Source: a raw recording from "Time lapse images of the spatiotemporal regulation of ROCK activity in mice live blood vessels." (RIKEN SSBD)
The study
Subcutaneous arterioles of living mice were imaged by two-photon microscopy before and after focal laser ablation, used as a vasospasm model. The collection covers FRET sensors for ROCK, ERK or PKA, a smooth-muscle calcium sensor, and several drug treatments.

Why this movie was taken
It is one PBS (vehicle) recording with the ROCK sensor. Top: grey, total sensor fluorescence (structure, not activity); blue, second-harmonic signal of collagen or striated muscle (inferred). Bottom: FRET/CFP ratio relative to baseline, blue 0.8, green 1.05, red 1.3 (higher = more ROCK activity), dimmed where signal is weak, grey where saturated. Channel identities are inferred. The sensor is in many cell types; the ratio is uncalibrated and unreliable in burned tissue and flowing blood. One optical plane, field 145 x 36 µm, 45 frames 5.01 s apart, 0 to 221 s. Frames 1-10 are baseline; 11-15 and 17-20 are black (no images). Ablation was not imaged; it is inferred to fall in the last pause, before frame 21 (101 s), though the earlier pause may also hold laser shots. The target position is not given. No motion or focus correction; focus shifts can change the ratio by several percent.

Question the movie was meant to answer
Do vessel shape and ROCK sensor ratio differ before and after focal laser ablation in a vehicle-treated mouse, and if so where and when?

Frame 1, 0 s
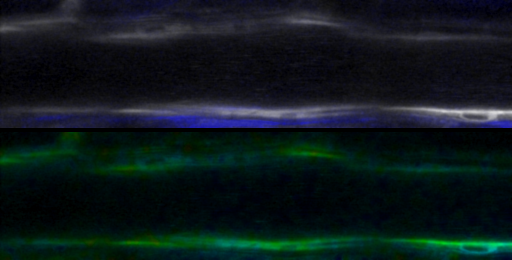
This is a living arteriole cut lengthwise by the optical plane: two thin walls flank an open lumen about 18-21 µm across between their inner edges. In arterioles generally, a flat endothelium lines the lumen and circumferential smooth muscle surrounds it. Calcium drives contraction through myosin light-chain kinase, while RhoA-activated ROCK sustains it by inhibiting myosin phosphatase, so the same calcium yields more tone (PMC12650322). Because many cell types carry the sensor, the thin wall signal here probably mixes endothelium and smooth muscle, which this view cannot cleanly separate. Second-harmonic signal just outside one wall is probably adventitial collagen, bracing the vessel. Along that same wall, a bright-rimmed oval with a dark centre is probably a cell whose nucleus excludes the sensor.

Focal laser injury will test whether damage makes the wall constrict, as in vasospasm, and whether ROCK activity rises with it, in vehicle without drug.

For now the vessel is at rest and open, its walls continuous and nearly parallel with no local pinch. The wall ratio sits near baseline, as normalisation dictates, so its patchiness, including the slightly lower value around the oval cell, does not establish differences in absolute ROCK activity. The dim lumen carries too little sensor signal to interpret, and one frame cannot show whether blood is flowing.

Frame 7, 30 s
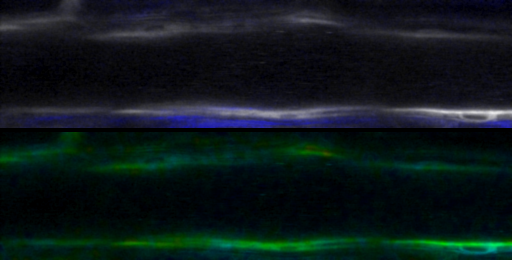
The arteriole holds its resting tone through this stretch of baseline: the lumen stays open, with no pinch and no travelling contraction. Both walls drift very slightly outward after the first 5 s, so the lumen is roughly half a micrometre to one micrometre (2-5%) wider than at 0 s along most of its length. That is too small to call dilation. A slow change of tone, pulse pressure, breathing or a slight change in the optical plane could produce it.

The wall's ROCK ratio creeps up by only about 1%, which a small change of focus could produce. Its warmer patches flicker between frames, notably in the bright segment of the thinner-looking wall, without growing or spreading, so they give no evidence of a ROCK pulse. The oval cell keeps its shape and slightly low ratio.

Brief, thin flecks appear in the lumen, each at a new place from frame to frame. They are probably sensor-carrying blood cells or platelets sweeping past, which would mean the vessel is perfused, though 5 s sampling cannot give speed or direction.

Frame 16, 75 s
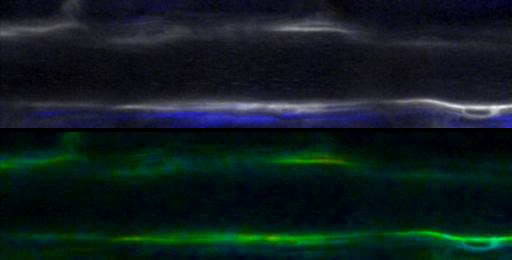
The arteriole has probably constricted modestly, and the change began before the imaging pause. From 30 to 45 s the collagen-backed wall near the oval cell bows inward by just under 1 µm and the lumen there narrows by about 1 µm. By 75 s both walls lie closer together along the whole segment. The lumen, about 18-21 µm wide at 45 s, is now roughly 14 µm near the oval cell and 16-19 µm elsewhere, a narrowing of about 10-20%. Shortening circumferential smooth muscle would draw both walls inward like this. However, collagen and the opposite wall's layers also look different, so the optical plane has probably shifted, and an off-centre cut would exaggerate the narrowing.

The cause is open. The early start favours spontaneous vasomotion, common in ear arterioles of conscious mice but rare under anaesthesia (PMC4188025), or slow drift of the tissue; laser shots in the pause could have added to it. No burn or wall break is visible.

The wall's ROCK ratio is slightly higher in patches, notably a longer stretch of the thinner wall, while the oval cell stays low. A focus shift could explain that, so it does not establish ROCK activation. Lumen flecks persist, suggesting continued perfusion.

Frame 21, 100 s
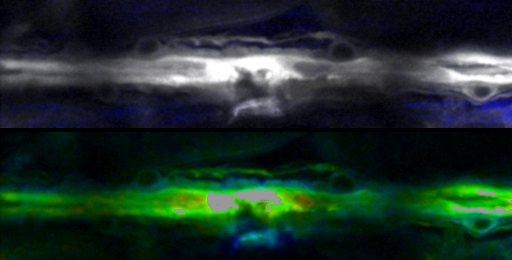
The arteriole has been focally injured and has constricted severely along the visible segment. Its lumen, 14-19 µm wide at 75 s, is largely replaced by a bright core roughly 8-9 µm across, with only narrow dark slits inside. A ragged dark gap, with a separate fragment left near the collagen-backed wall's former position, probably marks the ablation site.

Along the opposite wall, a scalloped layer now bulges outward, flanked by two round, dark-centred profiles about 6 µm across, with a wavy sheet slackened outside it. Shortened, thickened smooth muscle cells cut across would look like this, their nuclei excluding the sensor. The oval cell, or a neighbour now in plane, lies inward with its wall and looks rounder. Damage-evoked calcium entry could drive this contraction, with ROCK sustaining it, but neither is shown here. The core is probably crowded endothelium, perhaps with platelets or stalled blood; perfusion can no longer be judged.

The core's ratio is raised in places, whereas the scalloped layer reads 6-8% below baseline directly across from the gap but near baseline farther along. Burn fluorescence, saturation and newly sampled tissue make neither a reliable ROCK response. The unseen onset leaves the speed unknown, and a focus shift may contribute.

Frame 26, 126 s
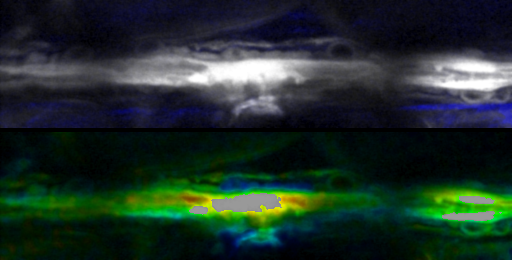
The injured arteriole stays clamped down, and the breach in its core largely fills. Bright material occupies most of the dark gap by 105 s and changes more slowly afterwards, leaving small pockets near the persistent wall fragment. A plug of platelets and stalled blood could do this, as could a collapsing laser-made cavity or tissue pressed in by contraction. The core remains about 8 µm wide and the outer sheet stays wavy, so the wall shows no sign of relaxing.

The ROCK ratio around the saturated core climbs over the first 10-15 s, on the lining opposite the breach from about 1.11 to 1.19 by 116 s, and then levels off. The scalloped layer facing the breach falls to about 0.87, and the core's edge on the collagen-backed side, beyond the injury, also sinks toward baseline. The rise fits ROCK activation, but near-saturated signal, burn fluorescence or incoming blood could mimic it, and the cell type is unclear.

Away from the injury, the oval cell flattens and a second ring appears beside it as the core's slits rearrange. Continued wall deformation may contribute, but the sharper collagen band suggests the optical plane shifted too.

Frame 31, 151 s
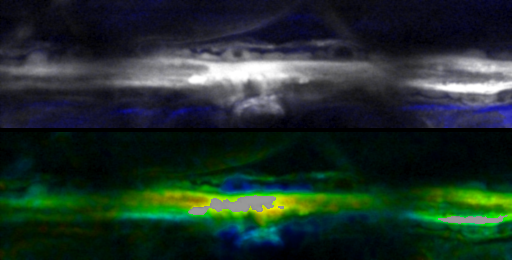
The injured arteriole remains in spasm, its core still about 7-8 µm wide, with no sign of the lumen reopening. This persistence fits sustained smooth muscle tone, although a plug could also hold the lumen shut.

The ROCK ratio's pattern changes unevenly. The lining opposite the breach eases only slightly, from about 1.19 to 1.15, and the hot flank away from the oval cell persists, while a milder elevation extends farther along the core toward the oval cell, mostly by 131 s. Activation spreading along the wall could do this, but so could sensor-bearing material redistributing. The wall fragment and the stretch of scalloped layer facing the breach stay below baseline.

Near the oval cell, one bright strand dims below saturation, revealing a mildly raised ratio. The neighbouring dark-centred rings fill in by about 141 s, most simply because the plane leaves their nuclei. Rounded profiles on both walls suggest that many, perhaps including the oval cell, are circumferential smooth muscle cut across. If so, the likeliest contracting cells away from the injury read at baseline or a few percent above it, too little to separate from a focus shift, and the elevated core may represent endothelium or blood.

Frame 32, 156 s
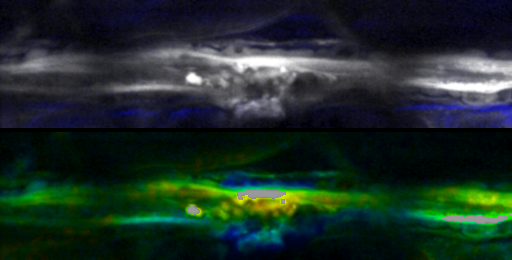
The constricted core abruptly comes apart beside the injury, and the vessel partly reopens there within 5 s. On the side away from the oval cell, the walls separate to about 9-10 µm with a dimmer space between them. Nearer the breach, the compact core breaks into granular clumps and dark pockets reaching toward the wall fragment. An isolated bright body is left in the lumen where a saturated tip of the core lay at 151 s, so it is probably a piece of that core rather than a newly arrived cell. The scalloped layer is carried outward with the lining, while the fragment hardly moves. The oval-cell segment and collagen barely change, so a whole-field focus shift is unlikely.

Blood pressure probably forced open a plugged or collapsed lumen; such speed suits mechanical release better than smooth muscle relaxing. Blood leaking through the breach, a bubble or an unrecorded further laser shot remain possible, and restored flow is not shown.

The ROCK ratio stays raised along the wall opposite the breach and among the clumps, while the scalloped layer facing it stays low. The newly separated wall on the collagen-backed side, beyond the injury, reads about baseline. Part of the earlier elevation may therefore belong to the opposite lining, but displaced debris and saturation prevent assigning it to ROCK.

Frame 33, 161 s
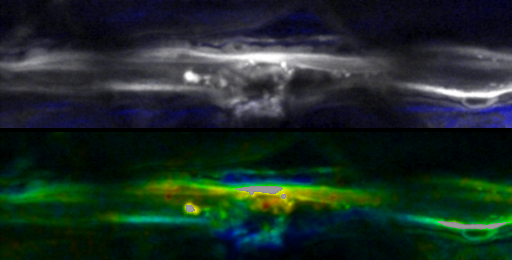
The arteriole's reopening now reaches the oval-cell segment, about 5 s after it began beside and beyond the injury. There the walls separate from roughly 7 to 12 µm, a darker lumen replaces the crowded core, and the bright inner wall bows outward. The collagen barely moves, so the oval cell is squeezed between it and the wall, becoming a flat-topped half-moon with its dark centre visible again. This fits returning blood pressure distending a collapsed vessel, and places the cell outside the lining, probably as smooth muscle. Relaxation may contribute, and the sharper nucleus suggests some shift in plane. Small bright bodies in the lumen hint at blood, but do not prove flow.

The ROCK ratio of the opened segment falls by a few percent as its core thins, so the earlier elevation probably included folded lining or trapped blood, although declining activity is possible. The two linings now differ beside the injury: opposite the breach the wall stays raised at about 1.1, whereas on the breached side, just beyond the debris, it drops below baseline, to about 0.95. Debris at the breach clears into larger dark pockets, and the scalloped layer facing it stays low. Raised ratio is therefore not a property of the whole lining.

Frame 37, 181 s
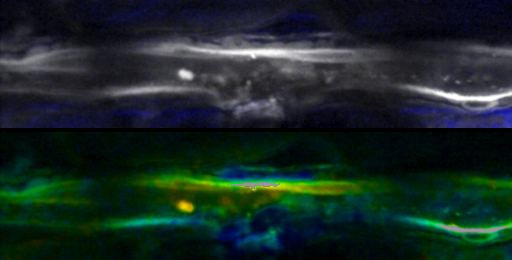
The injured arteriole keeps widening, and blood is probably moving through it again. The walls separate gradually to about 13 µm beside the oval cell and 10-11 µm on the far side of the injury, still well short of the 20-25 µm between wall centres at rest. This slower phase could combine pressure distension with relaxing smooth muscle, though tone clearly need not be gone.

Beside the breach, a strand of debris spanning the lumen survives to 166 s but is gone by 171 s, and hazy, granular, low-ratio material spreads from there toward the oval cell in place of the sharp dark pocket. Faint streaks by 176 s and scattered flecks at 181 s then appear in the oval-cell segment, as blood cells would. The isolated bright body creeps only 1-2 µm away from the breach, so it is probably anchored or sheltered from flow. No escaping stream is visible at the breach.

The ROCK ratio stays raised along the opposite wall, easing only from about 1.11 to 1.10 while its saturation shrinks. The collagen-backed lining beside the breach and the scalloped layer facing it remain low. Widening therefore does not coincide with a clear ROCK drop in the opposite lining; lower values in the lumen probably reflect incoming material or blood.

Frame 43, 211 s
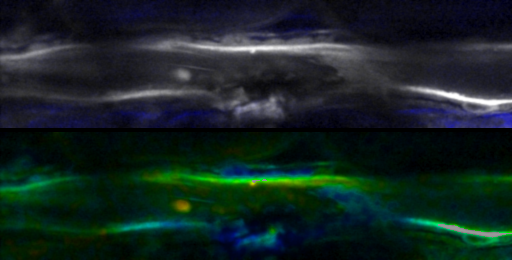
Blood flow has probably returned to the injured arteriole while its wall keeps yielding. Most of the debris beside the breach clears between 186 and 191 s, along with hazy, low-ratio material that lay between the breach and the oval cell. The lumen flecks give way to intermittent thin streaks along the vessel, clearest near the isolated body at 211 s, as fast blood cells drawn out by the scan would look. Walls separate gradually to about 15 µm beside the oval cell, flattening it further, and 13-14 µm beyond the injury, still short of the 20-25 µm at rest. Pressure distension and relaxing smooth muscle could both contribute.

At 211 s a hazy, low-ratio band suddenly slants across the lumen between the breach and the oval cell, sharply edged against a dark pocket. It lies in the stretch where similar material cleared 20 s earlier, so material may be gathering and washing away repeatedly there. It may be a new platelet clump or a stream of sensor-bearing blood; one frame cannot distinguish them.

The opposite wall's raised ROCK ratio narrows and softens to about 1.06 as saturation shrinks. Declining activity or thinning, unfolding lining could explain this. The collagen-backed lining beside the breach and the scalloped layer facing it stay low, while that layer reads near or slightly above baseline farther along, so its low value is local to the injury.

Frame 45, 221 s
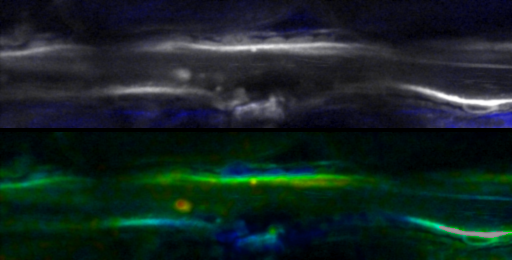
The arteriole clears the band across its lumen as flow probably resumes, but it ends the recording injured and still narrowed. The hazy, low-ratio band persists at 216 s, shifted slightly toward the oval cell, and is gone by 221 s, when thin streaks run through that segment. A loose platelet clump that lodged and then washed away fits this better than a steady stream; in other laser-injured arterioles, embolization is likewise a discrete, rapid loss of clot (PMC10771506). A passing blood front or a fold of wall remains possible. The opposite wall thickens inward beside the band at 216 s with a raised ratio, then thins again, so that brief ratio peak probably reflects moving or folded tissue, not a ROCK pulse.

Widening has stalled at about 15-16 µm beside the oval cell. Beyond the injury the walls draw together again, from 13-14 µm at 211 s to 12-13 µm, with the collagen-backed wall moving inward. Returning tone could do this, as could lower pressure or a small shift of plane; two frames cannot tell.

Overall, injury preceded severe constriction and partial reopening. The lining opposite the breach keeps a ratio about 6% above baseline, while the breached side's lining and the scalloped layer facing the injury read about 10% below it. A ROCK rise driving the spasm is therefore not demonstrated.

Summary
An arteriole sets its width by balancing blood pressure against the tone of circumferential smooth muscle. Calcium starts contraction, and ROCK sustains it by inhibiting myosin phosphatase. This vessel rested open at 0-45 s, its lumen 18-21 µm wide (20-25 µm between wall centres), with the ratio creeping up by only about 1%. It began to narrow near the oval cell at 35-45 s, and by 75 s the lumen was 14-19 µm, through vasomotion, unseen laser shots or a plane shift. By 100 s it was injured and severely constricted: a bright core of 8-9 µm, probably folded lining and trapped blood, replaced the lumen, and the scalloped outer layer and rounded cells bulged as shortened muscle would. This state lasted to 151 s while material filled the breach. At 156 s the core broke apart beside the injury, and by 161 s the oval-cell segment had opened too, probably forced by blood pressure. The vessel then widened gradually, with flecks and streaks suggesting flow. A transient low-ratio band, perhaps a platelet clump, crossed the lumen at 211-216 s. At 221 s the vessel remained narrowed, at about 12-17 µm between wall centres, and had narrowed again slightly beyond the injury.

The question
Partly. Shape clearly differs: the vessel is open at 0-45 s, tightly constricted at 100-151 s, and partly reopened from 156 s to 221 s. The narrowing already under way by 45 s makes the onset uncertain, and ablation itself was not imaged. The ratio also differs, but less interpretably. On the lining opposite the breach it rises from about 1.11 at 100 s to a plateau near 1.19 by 116 s, then declines slowly to 1.06 at 221 s. On the breached side it moves the other way: the lining beside the breach falls from about 1.07 to 0.91, and the wall fragment and the scalloped layer facing the breach stay near 0.87. Outer cells away from the injury read at baseline or a few percent above. Saturation, burn fluorescence, blood and plane shifts prevent equating these changes with ROCK activity. One vehicle recording, without an uninjured control, cannot show that ROCK drives the spasm.

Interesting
1. The constriction ends abruptly, opening beside the injury at 156 s and at the oval cell by 161 s. Pressure may dislodge a plug or pop open a collapsed lumen before muscle relaxes. Confidence is moderate. Faster imaging with labelled plasma and platelets, with and without platelet depletion, would test this.

2. The ratio change depends on position around the injury more than on cell layer. The low values cluster at the breach, in the lining beside it and in about 25 µm of scalloped layer facing it, while the raised lining lies opposite. Other recordings of this set show a similar low-ratio patch at the wound, in one at the saved laser target. Local damage or leakage may lower the ratio while less-hurt lining raises its ROCK activity, or burning may distort both. The pattern is clear, but its cause is uncertain. A ROCK-insensitive control sensor, cell-specific sensors and a ROCK inhibitor would separate these.

3. An isolated body stays in nearly the same place in the lumen from 156 to 221 s, creeping about 3 µm and keeping a high ratio as it dims while flow probably resumes. It appears where a saturated tip of the core lay before, and similar bright bodies appear beside the wound in other recordings, so it is probably adherent debris, detached endothelium or a platelet clump left by the injury rather than a leukocyte that arrived later. Confidence is moderate for its origin and low for its identity. Cell-type markers and three-dimensional stacks would identify it and show whether it is attached.

